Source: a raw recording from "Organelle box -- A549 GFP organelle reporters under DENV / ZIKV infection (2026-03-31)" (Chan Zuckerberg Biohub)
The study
Live A549 human lung adenocarcinoma cells, each well carrying one GFP-tagged organelle marker, were imaged in 3D on a spinning-disk confocal microscope in two uninfected wells, one Dengue-virus condition and one Zika-virus condition. The collection allows organelles to be compared with and without infection over time.

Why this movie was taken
It is one field of an uninfected control well (B4), one of 17 uninfected fields with this marker; the listed comparison is Dengue-infected well C4. Left panel: GFP-tagged PEX3, marking peroxisomes, as a maximum projection that may not span the whole cell depth (gamma 0.7, fixed contrast, brightest parts can saturate). Right panel: label-free phase of the same field, one plane, reconstructed from brightfield. There is no infection reporter, and the predicted nucleus and membrane channels are not shown. Scale 0.352 µm per pixel. Only 4 frames, at 0, 6, 12 and 18 h after the first frame, so cells can move, divide or detach unseen between frames. No correction for bleaching, drift or focus. The field was not chosen for what it shows and may be uneventful.

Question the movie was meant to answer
In uninfected cells, what are the distribution and brightness of the peroxisome signal and the number and shape of the cells, and do any of these change over 18 h?

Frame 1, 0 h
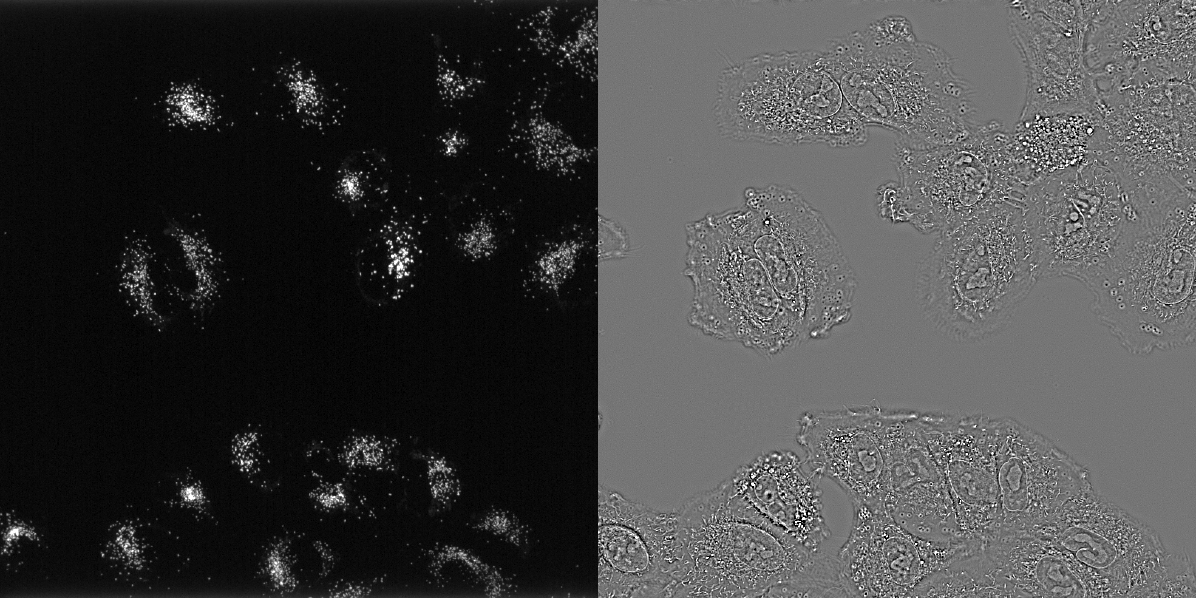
These A549 lung epithelial cells carry peroxisomes, small single-membrane organelles that oxidise very-long-chain fatty acids, help make ether lipids and handle peroxide. PEX3 sits in their membrane and docks PEX19, which delivers newly made membrane proteins, so PEX3-GFP reports where peroxisomal membrane is. In other work, peroxisomes also host the antiviral adaptor MAVS, and flavivirus capsid proteins bind PEX19 and lower peroxisome number. This uninfected well shows how much the population shifts without virus.

At the start the cells are mostly flat and spread, in adherent islands with open substrate between them. Each visible population consists of many separate puncta, as expected of dispersed peroxisomes, concentrated around the nucleus and sparse in the thin margins. That fits microtubule-based positioning, though the thicker cell centre also stacks more puncta into a projection. Cells differ: some gather peroxisomes into a tight juxtanuclear cluster, while the isolated pair holds them in two crescents flanking its closely apposed nuclei, perhaps sisters from a recent division. One cell has coarser, brighter puncta and a faint curved rim, possibly PEX3-GFP in the nuclear envelope or ER, as can happen with higher expression. Two compact, granular cells in phase may be rounding or stressed; one frame cannot say.

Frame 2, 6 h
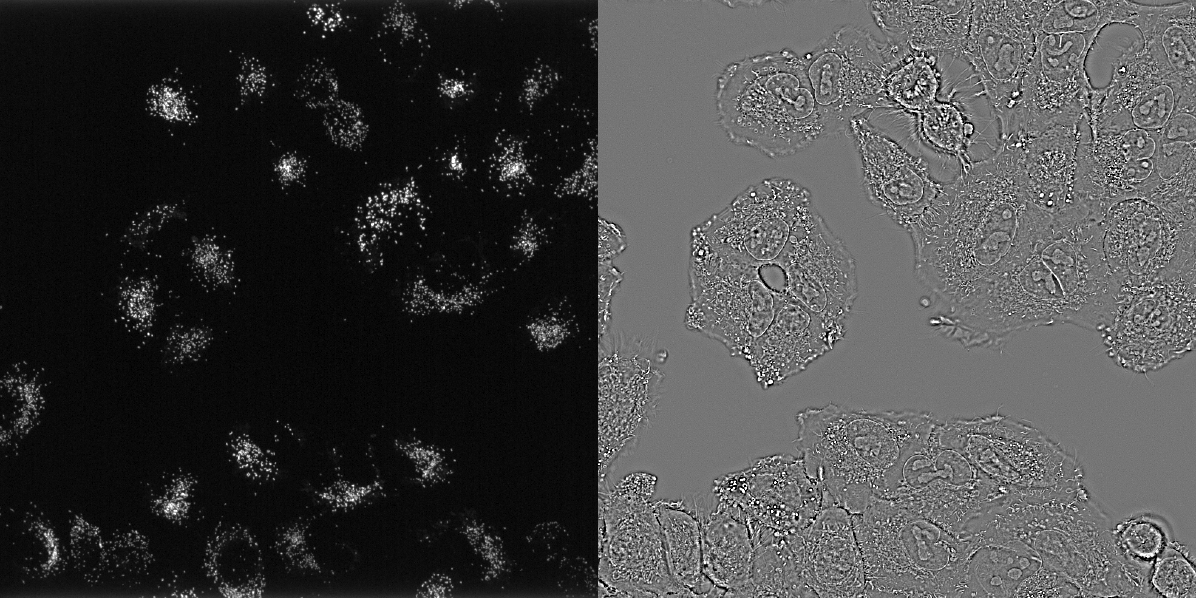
The uninfected cells are proliferating and sharing their peroxisomes among daughters. The isolated pair is now four cells around a small central gap, each with its own PEX3-GFP population, so both cells probably divided unseen within six hours. That near-synchrony supports the sister-cell guess. In the upper island, two rounded, still-touching cells with retraction fibres look like daughters finishing division. Their peroxisomes are scattered through each cell body instead of clustered beside the nucleus. Both inherited many, although one shows about twice the projected signal of the other, which may be unequal sharing or unequal depth in the projection. Loss of the interphase microtubule array could cause the scatter, but in HEK293 and HeLa cells mitotic peroxisomes gather at the spindle poles [PMC2633614], and no such polar clusters show here. A second touching, rounded pair with sparse, scattered puncta sits at the lower island's edge, probably another division.

Elsewhere peroxisomes remain separate puncta, with no field-wide change in brightness. The coarse, bright puncta persist in what is probably the same cell, now in an arc and still nearly twice as bright as is typical, so this cell-to-cell difference has lasted six hours. The granular cell in the lower island remains attached and spread, which argues against early death.

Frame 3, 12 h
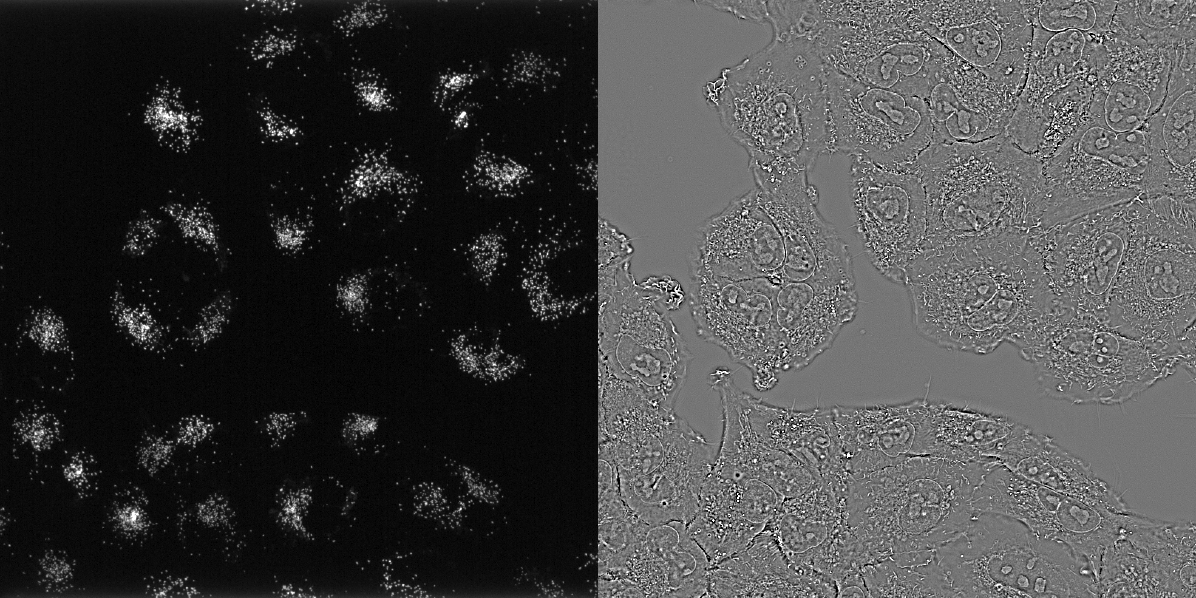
The uninfected cells are finishing division, respreading and closing space, and their peroxisomes return to an interphase layout. No rounded pairs remain: where the dividing daughters stood in the upper island there are now flat cells with clear nuclei, their peroxisomes gathered into compact clusters beside them. If these are the same daughters, this is what a rebuilt, centrosome-focused microtubule array would produce, supporting the idea that the earlier scatter belonged to division.

The four-cell colony has not divided again but has closed its central gap. Its nuclei crowd toward the shared junctions while all four peroxisome populations now sit farther out, about 20 µm from the junction against 11 to 13 µm for the nuclei. At 6 h only two of the four clearly faced outward, so the arrangement sharpened as the gap closed, possibly a common polarity toward the free edge. A cell from the upper island now meets the colony, so migration and spreading are joining the islands.

Peroxisomes remain separate puncta; brighter clusters may simply be denser in projection. A large flat cell at the coarse-puncta cell's position is probably the same one. Its puncta are still among the brightest few but now exceed the typical cell by only about a fifth, so the difference is fading, through turnover or dilution of PEX3-GFP, or a change in focus.

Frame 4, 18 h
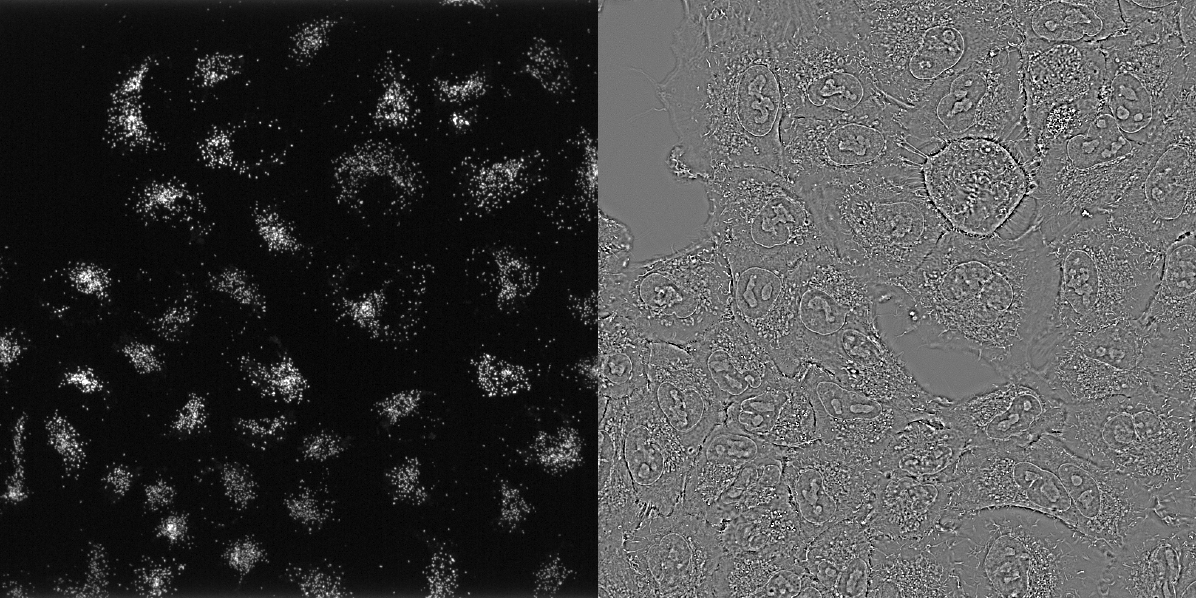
The uninfected cells have merged their islands into a nearly continuous sheet: bare substrate is now about 6% of the field against 40% at the start, in one small enclosed gap and one area still open at the sheet's margin. More nuclei and peroxisome populations occupy the field, consistent with continued division, although cells may also have migrated in. The four-cell colony is absorbed and its outward-facing peroxisome ring is gone, so any common polarity was temporary, probably reflecting the free edge.

Inside the upper part of the sheet, separated from the gap by a flat neighbour, a large cell has rounded up on retraction fibres. It has lost its nuclear outline and holds a bar-like structure about 12 µm long, probably a metaphase plate. Its peroxisomes spread as fine puncta, mostly on one side of a clear zone centred on that bar, so spindle and chromosomes probably exclude them. No pair of polar clusters is seen, unlike metaphase HEK293 cells [PMC2633614]. A flat cell with a nucleus and a brighter peroxisome cap stood here at 12 h. If this is the coarse-puncta cell, its puncta have dimmed to the typical level; rounding beyond the projected depth could contribute.

Neighbouring cells keep separate, juxtanuclear puncta, with no field-wide loss or brightening. Over 18 h, this control shows growth and cell-cycle rearrangement, without peroxisome depletion.

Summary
Peroxisomes handle lipid oxidation and peroxide metabolism, and PEX3-GFP marks their membranes. In interphase these A549 cells hold them as separate puncta near the nucleus, probably positioned along microtubules. At 0 h the cells formed islands with wide open substrate. By 6 h the isolated pair had become four cells, and a touching, rounded pair in the upper island, probably daughters finishing division, carried scattered puncta in both bodies; a second rounded pair stood at the lower island's edge. By 12 h flat cells with juxtanuclear clusters stood where the upper pair had been, consistent with microtubules reorganising after division, though identity across the gap is inferred. The four-cell colony had closed its central gap and all its peroxisomes faced outward. By 18 h division, spreading and probably migration had merged the islands into a nearly continuous sheet, and the outward arrangement was gone. A large rounded cell, probably in metaphase, held fine puncta around a clear zone centred on a plate-like bar. Peroxisome populations thus grew in number with the cells and rearranged with cell cycle and neighbours.

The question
The movie answers largely for the field, only partly for single cells. All four frames show peroxisomes as separate, mostly perinuclear puncta, dispersed in dividing cells (6 h, probably 18 h). Brightness varies between cells but shows no field-wide trend: the typical punctum stays within about 7%, and signal per cell-covered area within about 12%, with similarly small changes in two other uninfected fields. Saturation, projection depth and uncorrected bleaching or focus limit finer conclusions. Cell number clearly rises: distinguishable peroxisome populations go from about 25 at 0 h to about 45 at 18 h, by eye, detected puncta rise about 1.8-fold, and cells spread from about 60% to 94% of the field. Cells remain mostly flat; the rounded ones are best explained by division, and the sheet becomes more crowded. Absolute peroxisomes per cell, death rates and lineages cannot be established from four frames, nor can one control field show what Dengue does.

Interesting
First, peroxisomes scatter through the rounded pair at 6 h but surround a clear zone at the probable metaphase plate at 18 h. These may be different mitotic stages, with spindle exclusion in the second; I am moderately confident. Neither shows the polar clusters reported in HEK293 and HeLa mitosis [PMC2633614], and the 6 h daughters differ about twofold in projected signal, so inheritance here may be less ordered. Imaging every few minutes with DNA and tubulin labels, in full depth, would test this and measure inheritance.

Second, all peroxisome populations faced outward in the four-cell colony at 12 h, only two clearly at 6 h, and none kept that ring after it merged. Contact with neighbours may orient centrosomes toward free edges, although nuclei being pushed inward could give the same pattern. Confidence is low, from one colony; micropatterned colonies with a centrosome marker would separate these.

Third, one large cell began with puncta nearly twice as bright as is typical, was only about a fifth brighter at 12 h, and is probably the mitotic cell at 18 h, with puncta of typical brightness. PEX3-GFP may have been turned over or diluted across more peroxisomes, or focus and depth may have changed. Confidence is low because identity is inferred; continuous tracking with a second peroxisomal marker would tell.

